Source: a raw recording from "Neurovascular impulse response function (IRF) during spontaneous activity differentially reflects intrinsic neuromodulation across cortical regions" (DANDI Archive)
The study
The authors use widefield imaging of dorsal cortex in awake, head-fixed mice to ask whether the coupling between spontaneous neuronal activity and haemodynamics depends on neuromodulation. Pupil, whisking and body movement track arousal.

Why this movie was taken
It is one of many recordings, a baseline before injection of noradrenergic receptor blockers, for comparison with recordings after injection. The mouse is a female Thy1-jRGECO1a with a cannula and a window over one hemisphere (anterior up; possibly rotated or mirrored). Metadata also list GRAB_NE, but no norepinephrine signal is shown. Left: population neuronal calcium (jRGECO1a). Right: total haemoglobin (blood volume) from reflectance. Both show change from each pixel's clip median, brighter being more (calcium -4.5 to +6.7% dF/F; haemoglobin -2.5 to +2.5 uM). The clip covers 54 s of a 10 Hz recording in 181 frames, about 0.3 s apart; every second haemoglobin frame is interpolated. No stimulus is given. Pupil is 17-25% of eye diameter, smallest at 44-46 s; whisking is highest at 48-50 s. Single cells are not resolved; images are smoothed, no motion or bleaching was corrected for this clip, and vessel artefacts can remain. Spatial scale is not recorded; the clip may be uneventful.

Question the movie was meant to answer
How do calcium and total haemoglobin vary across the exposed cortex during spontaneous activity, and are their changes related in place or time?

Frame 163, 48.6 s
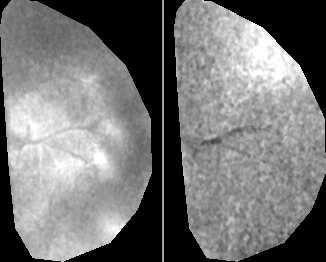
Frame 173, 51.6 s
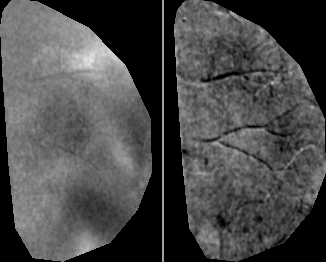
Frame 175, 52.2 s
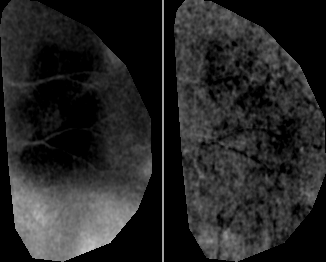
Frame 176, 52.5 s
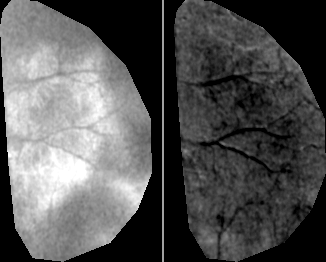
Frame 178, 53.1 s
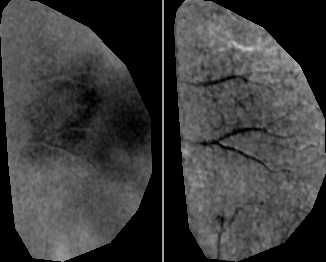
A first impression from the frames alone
Blood volume drains while the medial-central network fires harder: a shared vasoconstrictor drive may override local coupling during arousal. Frames: medial-central populations fire from 48.6 s and reach their strongest burst at 50.7 s. Haemoglobin rises at 49.2-49.8 s, then falls everywhere, is below median by 51.0 s and very low at 52.2 s. No medial peak follows the larger burst. The fall starts before the neurons go silent, so silence cannot have caused it. It coincides with the heaviest whisking and a widening pupil. Over the clip, the summary measured a shared haemoglobin swing that leads mean calcium by about 0.6 s and opposes it about 2 s later, while regional haemoglobin follows regional calcium by about 0.9 s. Knowledge: noradrenaline can constrict cortical vessels and tracks arousal. Inference: blood volume may be the sum of a local, calcium-driven dilation and a hemisphere-wide constriction linked to arousal. Apparent coupling would then fail whenever the second term is large, with dilation still intact. Blood pressure or vasomotion could produce the same pattern.

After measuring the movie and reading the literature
Blood drains cortex-wide while its neurons fire hard
In one episode in one mouse, blood volume fell across the whole visible cortex while nerve cells were still firing strongly, and the local link between firing and blood stayed readable through most of the fall; what pushed the blood out was not measured, though the dataset's authors already attribute such mismatches to noradrenaline.

In one event in one mouse, the observation holds. From 48.3 s medial and central cortex fires in a bout that peaks at 50.7 s, while the mouse whisks most and its pupil recovers. Blood volume peaks at 49.8 s, is falling by 50.4 s, and by 52.2 s is below median in every pixel: a 2.7 uM swing. Calcium falls below baseline only at 51.9 s, so silence cannot start the drain. Order is known to about 0.6 s.

The decisive tests come first, because they cannot be run: the norepinephrine signal, blood pressure and breathing are not in the movies. Cause and mechanism are untested, and a fall in total haemoglobin is not itself proof of constriction.

What can be tested is the form. A kernel learned from regional differences before 45 s predicts the regional pattern in the event (r = 0.70; 15 time-shifted controls at most 0.21), and local coupling beats such controls in 6 of 6 movies. It weakens as the field drains, from 0.83 to 0.18, so it is present, not unchanged. What remains is 90% shared, and a calcium-only whole-field filter gives about a quarter of the depth.

How general is it? Low blood volume meets 8 of 10 strong calcium bouts at baseline and 0 of 5 under blockade, but none of 2 in one baseline mouse, and steep falls (3 of 10) are all in this movie. The opposed phase at 2.1 s is in 3 of 4 baseline and 0 of 2 blockade clips. Two facts speak against arousal as the driver: in the same mouse's other baseline clip a deep trough comes without extra whisking, and the nearly equal dip at 20.4 s comes with a flat pupil. Whisking precedes lower blood volume in 2 of 6 movies, both this mouse, though adding it improves prediction slightly in 4 of 4 baseline movies. Blockade animals have nearly closed pupils, so drowsiness is an alternative.

Could processing have made it? Each clip is a 54 s excerpt chosen by others, with its own median subtracted: this sets where zero lies but not a 2.7 uM swing. Interpolation smooths every second haemoglobin frame; sampling at 1.67 Hz may alias breathing; hemisphere averaging exaggerates nothing, since all 54 blocks fall. Subtracting the hemisphere mean, however, hides any shared undershoot from the local kernel, so a calcium-driven undershoot stays possible. Motion is unrelated.

I commit to a shared term plus local dilation (85%), arousal-driven (55%), mainly noradrenergic (45%). The dataset's abstract already reports the calcium-plus-norepinephrine model and vasoconstriction; PMC4922613, the nearest paper opened, has local plus global components linked to pupil. What is left is one well-illustrated example.

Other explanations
A. Biphasic or undershooting response to widespread calcium itself, no separate drive: FOR, 8 of 10 baseline bouts are met by low HbT, some without whisking; anticorrelation weakly present before 46 s (r = -0.24); right sign from calcium alone. AGAINST, about 28% of depth, though from 54 s of training data and a linear filter. The local kernel's lack of a negative limb does not exclude it, because subtracting the hemisphere mean removes any shared undershoot. About 20%.
B. Vasomotion with chance timing: FOR, 13 dips, nearly equal one at 20.4 s. AGAINST, calcium-HbT lags exceed circular-shift nulls in the main movie. About 10%.
C. Blood pressure or breathing with movement: fits a uniform fall; not recorded; HbT point-sampled at 1.67 Hz may alias breathing. About 15%.
(A, B, C and the 55% arousal-driven vascular term are alternatives for the main cause of the drain; mixtures are likely.)
D. Motion or correction artefact: disfavoured; under 5%.
E. Neural silence: excluded; HbT falls by 50.4 s, calcium goes negative at 51.9 s.
F. For the blockade contrast: drowsiness instead of receptor block. Pupil is 0-13% with little whisking; cannot be separated.

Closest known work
Nearest opened: dataset 001543 abstract (record): same Ca + NE model, same dataset; this single event is not described there. Nearest paper opened: PMC4922613 (passages): haemodynamics in awake mouse visual cortex = local + global, the global part correlated with pupil, noradrenaline suggested; visual stimulation, no calcium or NE imaging. Left as new after these: only the description of one event.
PMC11209646 (passages): negative pupil-haemodynamic correlation in frontal/motor cortex, NE vasoconstriction offered; voltage, no NE sensor.
PMC10592480 (passages): jRGECO-type widefield with HbT; mostly positive coupling at 1.5 s; contrary emphasis.
PMC8802326 (passages): movement, heart and breathing confound awake haemodynamics (rival C).
PMC11177117 (passages): jRGECO1a + GRAB-ACh + haemoglobin widefield system; method only.
PMC10238096: not opened, search abstract only.
PMC3519408 (Bekar 2012): attempted, not in open collection.

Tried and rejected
Motion and saturation as causes. Calcium-only filter as full explanation (CV R2 0.24; residual -1.15 uM at 52.2 s). Pupil as predictor (dPupil-dHb r = 0.27, pupil to next bin -0.05). Whisking effect as general: 2 of 6 movies, one mouse, 2 s bins and 26 shifts; rec_16137858 has the opposite sign (r = +0.21). Local kernel applied to total calcium: predicts a rise (+0.65) in medial cortex when -1.49 is seen, which also inflates the 'most negative remainder' at 52.2 s. My earlier wording that local coupling is 'unchanged' in the drain: withdrawn. Blockade as a clean test of NE: rejected (arousal differs). Calcium map as source of the drop's map: weak (r = -0.27; r = -0.83 with preceding level, partly regression to the mean).

